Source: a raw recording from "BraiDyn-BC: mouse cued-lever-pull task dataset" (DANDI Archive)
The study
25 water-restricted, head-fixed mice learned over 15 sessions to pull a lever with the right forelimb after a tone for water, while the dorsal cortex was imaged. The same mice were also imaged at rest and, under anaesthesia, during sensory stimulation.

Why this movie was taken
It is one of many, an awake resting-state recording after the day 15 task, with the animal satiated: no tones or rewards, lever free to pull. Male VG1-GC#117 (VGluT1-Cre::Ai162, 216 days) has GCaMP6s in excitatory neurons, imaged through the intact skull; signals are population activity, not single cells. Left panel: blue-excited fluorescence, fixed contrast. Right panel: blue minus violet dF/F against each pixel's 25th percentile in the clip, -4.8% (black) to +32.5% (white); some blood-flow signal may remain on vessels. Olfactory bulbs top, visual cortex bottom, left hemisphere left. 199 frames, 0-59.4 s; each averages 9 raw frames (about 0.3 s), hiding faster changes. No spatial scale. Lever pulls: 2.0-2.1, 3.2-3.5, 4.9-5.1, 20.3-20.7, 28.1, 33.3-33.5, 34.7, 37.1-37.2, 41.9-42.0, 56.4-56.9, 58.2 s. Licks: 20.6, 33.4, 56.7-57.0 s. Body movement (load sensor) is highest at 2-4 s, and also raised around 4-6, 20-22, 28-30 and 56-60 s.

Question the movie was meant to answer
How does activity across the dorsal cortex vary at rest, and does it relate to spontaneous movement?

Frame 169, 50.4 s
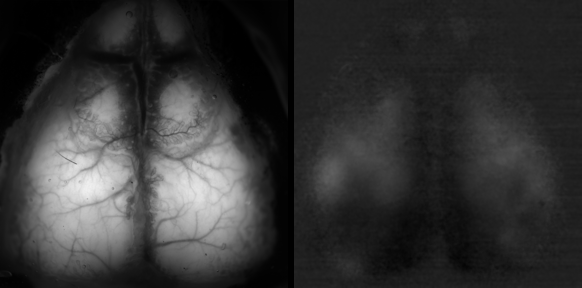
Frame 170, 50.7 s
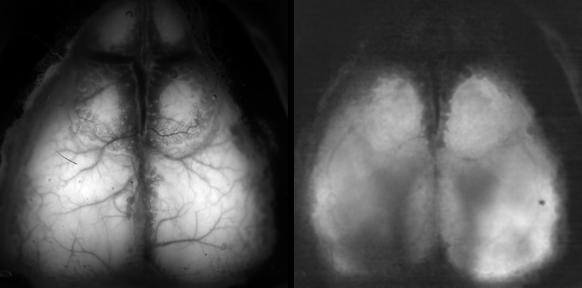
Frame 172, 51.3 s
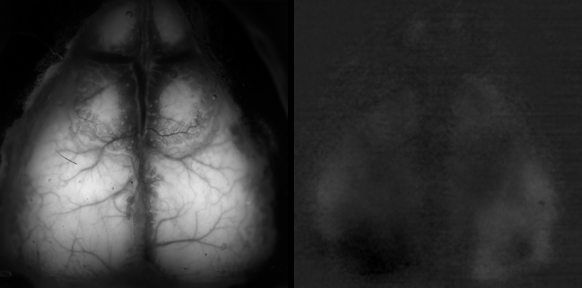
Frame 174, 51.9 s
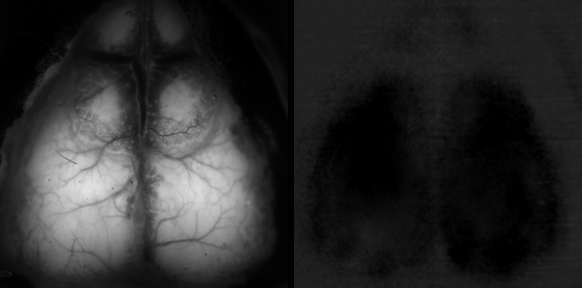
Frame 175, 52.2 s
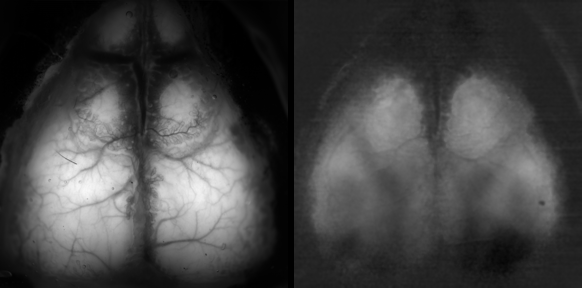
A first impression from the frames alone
Near-global troughs flip within one 0.3 s step into frontal-lateral bursts, twice. Seen: at 44.1 s and 51.9 s nearly all of both hemispheres is near the display floor while the bulbs stay close to reference. By 44.4 s and 52.2 s frontal and lateral cortex are strongly active. Notes report that uncorrected fluorescence falls equally, which argues against blood subtraction, and the spared bulbs argue against a lamp dip. Established knowledge: slow-oscillation down states are followed by synchronous up states, and parts of awake cortex can enter such states in drowsiness. Inference: a satiated, still mouse may be showing wake-time down/up events with a frontal-lateral restart. Two cases only, and no EEG or pupil data here.

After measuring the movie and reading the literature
Two cortex-wide dips end in frontal bursts
In one awake, still mouse, calcium signal twice fell slightly below its resting level across almost the whole top of the cortex and both times the front flared up within a third of a second, but this sharp flip was repeated after at most 1 of 14 similar dips in the other recordings.

What would decide the cause could not be run: there is no LFP, spiking, pupil or face video here, and frames average 0.3 s. Drowsiness and neuronal silence are therefore untested.

What is seen is real. In 2 of 2 near-global dips in this clip (44.1 and 51.9 s), 99% and 95% of cortical pixels fell below -2%, and frontal cortex then rose 12 and 18 points in one step. The display clips the dips, but unclipped blue fluorescence shows the same 4.2% median fall. Estimated violet is flat, the bulbs do not fall equally and registered motion is at most 0.05 px. The two rebounds differ: the first is frontal-lateral, the second nearly cortex-wide. Both dips come after strong activity.

Could processing have made it? The 25th-percentile baseline makes values below zero routine for any pixel, but not a simultaneous fall across 95-99% of the cortex. Averaging makes the jump look instantaneous and hides order and true burst width. The 60 s excerpt from a 10-minute session limits the count to two, and the cases were picked after viewing.

The link between dip and burst is weak outside this clip. At an 8-point threshold, jumps end 3 of 16 near-global dips against 0.23 expected by chance (p=0.0016), but two of the three are the discovery cases; elsewhere it is 1 of 14, and 0 of 14 at 12 points. The same mouse's task movies give 0 of 3. Five of seven frontal jumps here need no near-global dip, and partial dips at 36.0 and 54.6 s end in rises of about 5.6 and 1.0 points. Frontal-first rebound is as common after shallow minima here and uncommon in the two other resting mice.

The most economical reading, at about 40%, is ordinary synchronised quiet-wake or drowsy alternation, already discussed in PMC5401891. One rival deserves attention: brief, large frontal peaks occur 5, 5 and 4 times in this mouse's three movies and 0 times in three other mice, resembling interictal-like events reported in some GCaMP6 lines (PMC5604087). Many of its task peaks sit beside pulls or tones, and the 44.4 s rebound is too small to belong, so this is not established. Unrecorded facial movement is a third possibility: rebound frame 149 has a high motion residue.

The source passages read do not report the events. What remains as new is two examples in one mouse. The full 30 Hz session with face and eye video would be the next test.

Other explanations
1. Interictal-like events of GCaMP6 transgenic mice, about 30%. For: frontal peaks of prominence at least 18 points and width at most 0.8 s number 5, 5 and 4 in this mouse's three movies and 0 in the three other mice; rate 0.07-0.085 per s, bilateral and antero-lateral, near Steinmetz's roughly 0.1-0.5 Hz. Against: the 44.4 s rebound is not in that cluster (prominence 8.1); by comparison with event lists, about 6 of the 9 task peaks fall within about 0.3 s of a pull or tone; burst maps vary (pairwise r 0.72-0.90); 0.3 s averaging hides true width; no LFP; no paper found testing VGluT1-Cre::Ai162.
2. Small face, whisker or eye movement, or brief arousal, triggers bursts that happen to end a dip, about 25%. For: visual flashes at 14.4 and 46.2 s carry edge-like motion residue; frame 149 is at the 92nd motion percentile; many task bursts sit beside pulls. Against: load sensor low, no pull or lick; frame 175 unremarkable.
3. Blood-flow subtraction, lamp, focus or whole-field motion makes the dips, under 5%. Against: checks. In its favour: dim non-brain pixels track the cortex (r=0.97) and fall 2-3%; scattered cortical light is the likely cause, but this is not proven.

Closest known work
Nearest: PMC5401891 (opened, passages), global slow-wave motifs in mouse cortex by voltage imaging from anaesthesia to awakening; its introduction already cites synchronous active/silent alternation in awake rodents. Same: cortex-wide alternation. Differs: voltage, anaesthesia, motifs from sensory areas. Left as new: only two calcium examples in an awake resting mouse with a front-weighted rebound.
PMC5648115 (opened, passages): GCaMP6 delta activity runs from frontal somatomotor to visuoparietal areas under anaesthesia, altered when awake. Same: transcranial wide-field calcium. Differs: anaesthesia, no individual resting dips.
PMC5604087 (opened, passages): brief large bilateral antero-lateral interictal-like events in some GCaMP6 lines. Differs: genotype, LFP proof; no preceding trough in passages read.
PMC7758068 (abstract passage only): head-fixed mice often fall asleep during imaging.
PMC12632314 and PMC6510533: not opened, seen as search hits only.

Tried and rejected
Lamp, blood-flow subtraction, motion and duplicate frames as causes of the dips. A stereotyped dip-to-burst rule: 0 of 3 exits in the same mouse's task movies. A frontal-first rule: not specific to deep minima. A consistent undershoot after frontal jumps: minima from +2.4 to -3.8% after the seven jumps against a random median of -0.6%. Local refractoriness (right visual cortex strongest at 50.7 s, silent at 52.2 s): one case only. Threshold dependence: across cut-offs the dip-jump association in this mouse's three movies ranges from p=0.008 to 0.069, discovery events included.

